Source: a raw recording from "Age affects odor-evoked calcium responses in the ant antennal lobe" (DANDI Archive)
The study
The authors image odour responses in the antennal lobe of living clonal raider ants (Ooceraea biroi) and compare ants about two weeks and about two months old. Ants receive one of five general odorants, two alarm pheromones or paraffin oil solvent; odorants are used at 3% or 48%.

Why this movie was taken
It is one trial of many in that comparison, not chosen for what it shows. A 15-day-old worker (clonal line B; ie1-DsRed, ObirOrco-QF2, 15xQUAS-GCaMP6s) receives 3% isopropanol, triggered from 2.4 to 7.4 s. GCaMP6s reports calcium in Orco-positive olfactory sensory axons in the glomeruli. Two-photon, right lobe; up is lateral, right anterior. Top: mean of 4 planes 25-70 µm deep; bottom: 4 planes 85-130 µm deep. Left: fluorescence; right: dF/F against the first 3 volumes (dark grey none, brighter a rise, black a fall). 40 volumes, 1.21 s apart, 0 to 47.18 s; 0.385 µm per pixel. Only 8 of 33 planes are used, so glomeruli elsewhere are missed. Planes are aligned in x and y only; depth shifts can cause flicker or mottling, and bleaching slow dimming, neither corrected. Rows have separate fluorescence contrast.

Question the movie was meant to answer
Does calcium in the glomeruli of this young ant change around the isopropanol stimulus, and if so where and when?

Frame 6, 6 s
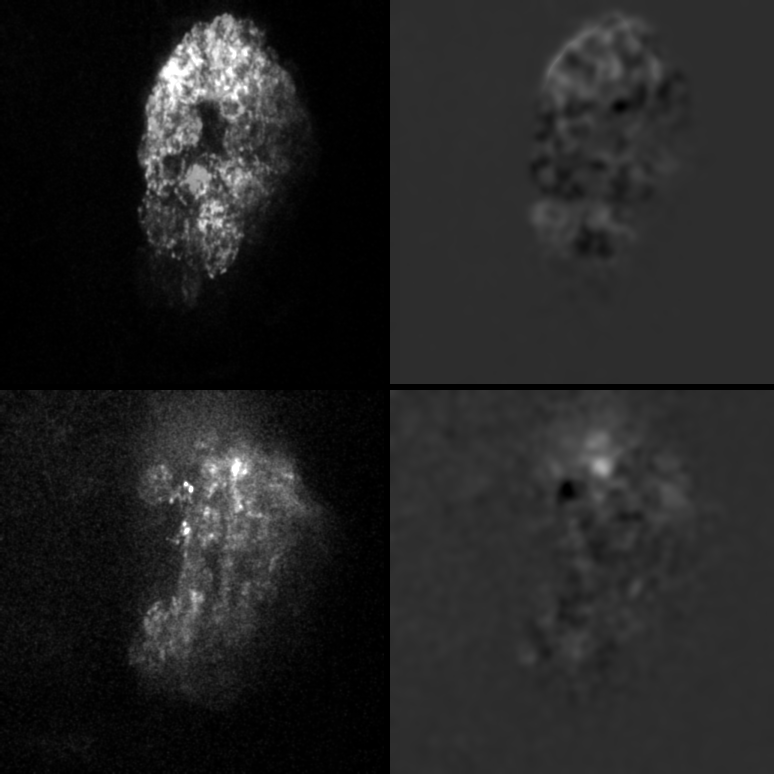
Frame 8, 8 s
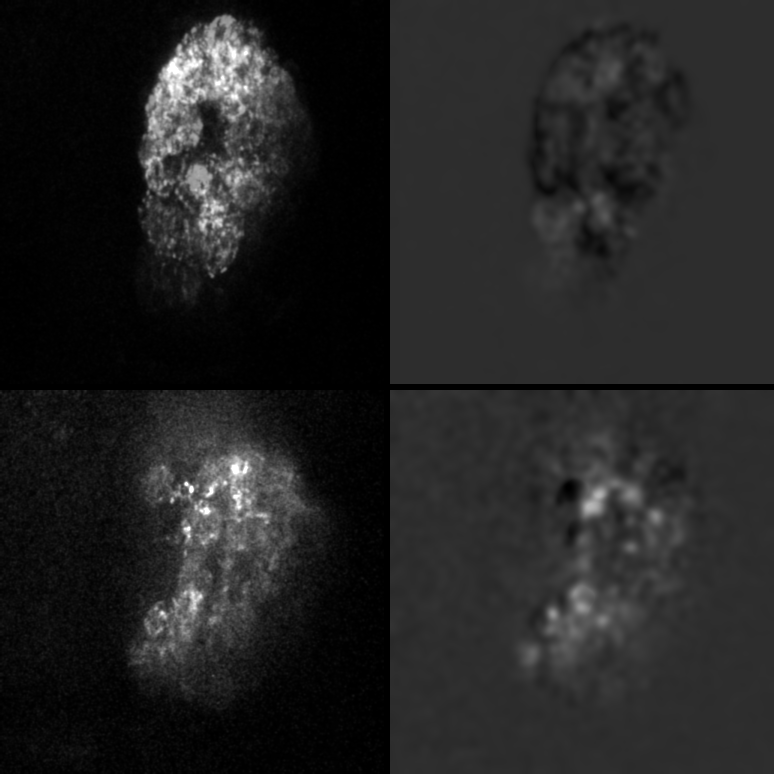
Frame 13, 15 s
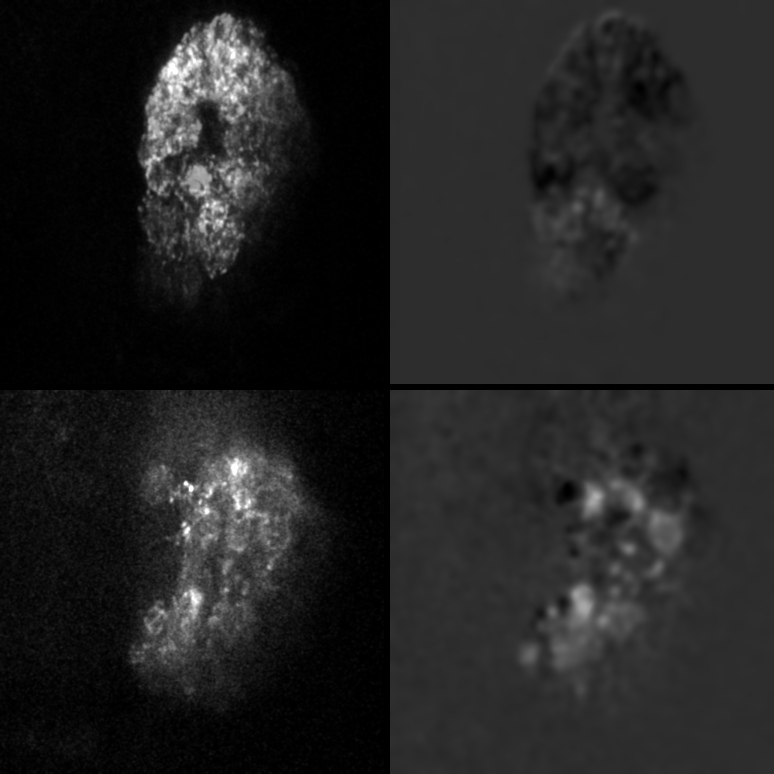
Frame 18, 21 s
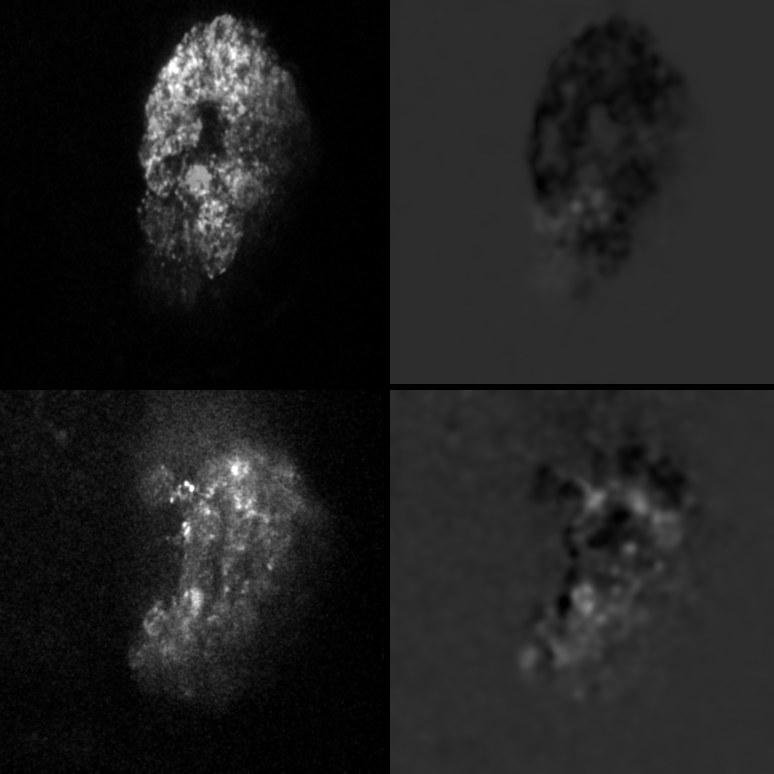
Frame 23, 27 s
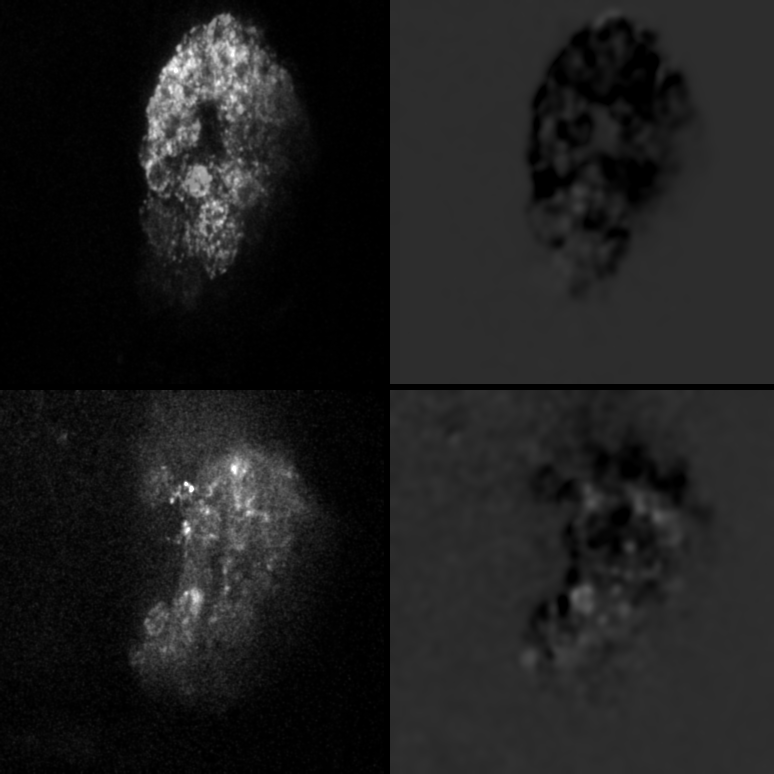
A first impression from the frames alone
Large, long-lasting rise in deep sensory terminals that begins near odour offset. Seen in frames: these terminals change little while the odour is on, climb steeply between about 7 and 8.5 s, reach nearly 70% by about 10 s and fade together over some 20 s. Established: GCaMP6s usually falls within a few seconds once firing stops, and fly sensory axons include some that respond at odour offset. Inference: Orco axons may have an offset or rebound response, firing may persist while isopropanol is retained in the sensilla, or a less sensitive receptor may respond late to accumulating odour. The notes report the same places and similar times in a second isopropanol trial, and not with propionic acid. Deep puncta and outlines also changed at onset, so part of the rise may be displacement.

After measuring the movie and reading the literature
Late, slow isopropanol rise in one ant
In both isopropanol trials of one young ant, but in neither of two other young ants, a brief early signal in a few sites of the smell centre was followed 3 to 4 seconds later by a rise in deeper nerve endings that faded slowly; whether the odour was still at the antenna when that rise began was not measured.

The late deep rise is real in the movie, but it belongs to one ant: 2 of 2 of its isopropanol trials, 0 of 2 other young ants, 0 of 2 propionic acid trials. One other ant is a clean negative once its movement ends; the other's deep planes are noisy. No solvent trial, odour measurement or varied pulse was available, so cause is untested.

In the main movie the deep areas go from 11% at 7.3 s to 45% at 9.7 s, half-rise 7.9 s, half-fall 20.6 s. Only a small spot nears 70%. In the second trial the same area rises 49%, half-rise 8.9 s, and response maps correlate 0.61; with propionic acid the area only dims.

Could the processing or the brain's movement produce it? Each panel averages four planes 15 µm apart, aligned only sideways, so a depth shift could swap structures in and out. In the main movie, windows whose fine texture stayed like baseline still brightened 43-45%, with their texture amplified 1.4-fold, as calcium predicts; propionic acid and a moving ant gave dimming. Against this, most of the area lost texture match at onset, texture loss correlated with brightening (0.47, 0.53), and in trial 2 the few stable windows rose only 20-25%, less than the rest. Trial 2's map also resembles its later drift (r=0.53). Displacement therefore contributes, perhaps substantially in trial 2.

Is it an offset response? Other sites provide a clock. A lateral deep patch and shallow sites half-rise at 4.4-5.5 s, and the patch peaks at 6.0 s in both trials; the deep rise follows 3-4 s later in an unrelated map. The first response comes 2-3 s after the trigger, and Methods mention a 3 s delay before air is redirected for 5 s. Odour may thus stay at the antenna until about 10 s, beyond the start of the deep rise. The deep rise also shifts by about 1 s between identical trials. Both weaken the offset reading without excluding it. Late recruitment by slowly building and clearing odour is the most economical account; an intrinsic delay remains open. The order of events is seen; the mechanism is inferred.

The source paper describes broad isopropanol responses in young ants and takes frames 9-14 as peak, the window of this rise; its figures could not be seen. The nearest opened work shows off and prolonged calcium responses in fly sensory axons, with delayed and offset motifs in locust receptor neurons. What remains new is the early-then-deep order in one ant.

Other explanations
1. Offset or rebound response, about 12%. FOR: deep half-rise is 0.5-1.5 s after nominal offset; off responses exist in fly ORN axons and locust ORNs. AGAINST: 1 s shift between trials, weak rise before 7.4 s, real offset at the antenna probably later. Not excluded; needs varied pulse length.
2. Delay set by the receptor neuron or antennal lobe with prompt odour arrival and clearance, about 18%. FOR: early and late sites separate by 3-4 s in both trials; locust ORNs have a delayed motif. AGAINST: nothing here separates it from slow odour.
3. Depth displacement as main cause, about 15%. FOR: texture loss at onset that stays, its correlation with dF/F (0.47, 0.53), weaker rise in trial 2's stable windows, trial 2's drift-map similarity, opposite shallow change in main. AGAINST: 43-45% rise with texture gain 1.4 in main's stable windows; two trials share the map; gross movement in ant B dimmed the deep planes. Texture loss is also expected if only some axons brighten, so it is not decisive.
4. Solvent, airflow or valve effect, about 3%: absent in one propionic acid trial through the same system; solvent itself untested.
5. Other, about 2%.

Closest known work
Nearest opened: PMC5960692 (passages), fly ORN axon calcium. Same: sensory-axon calcium to alcohols and acids with on, off and prolonged classes (medians 25, 44, 27%). Differs: fly, 10 s pulses verified by PID, most positive responses fall rapidly after offset.
PMC9925048 (passages): locust ORN spikes with excitatory, delayed, offset and inhibitory motifs. Same: delayed and offset classes at the receptor neuron. Differs: spikes, 1 s and 4 s pulses.
PMC2841603 (passages): Camponotus antennal lobe; some glomeruli peak several hundred ms after offset and return over seconds. Differs: projection neurons, 1 s pulses.
PMC6581506 (passages): fly ORN axon calcium is sustained through long odour; no delayed onset in the passages read.
PMC11265976 (source, opened).
PMC10334690 (Hart 2023, probably closest in method): not in the open collection.
LEFT AS NEW: only the order and places, an early lateral/shallow and a 3-4 s later deep component, in ant Orco axons, in one animal.

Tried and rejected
Offset-locking read from the trigger clock alone: weakened by the late first response and the 1 s trial difference, not excluded. One common transport delay as sole cause: does not fit, since other sites in the same trial respond 3-4 s earlier; scan order within a 1.21 s volume is too short. In-plane motion: shifts too small. Bleaching: wrong sign for the rise, but it and drift shorten the measured decay, so half-fall times are uncertain. Saturation: negligible. Generalisation to young ants: rejected, 0 of 2 others. Stable-texture test: clear for main, weak for trial 2. Ant C's shallow rise from about 25 s was not pursued. One script failed part way and was rerun.

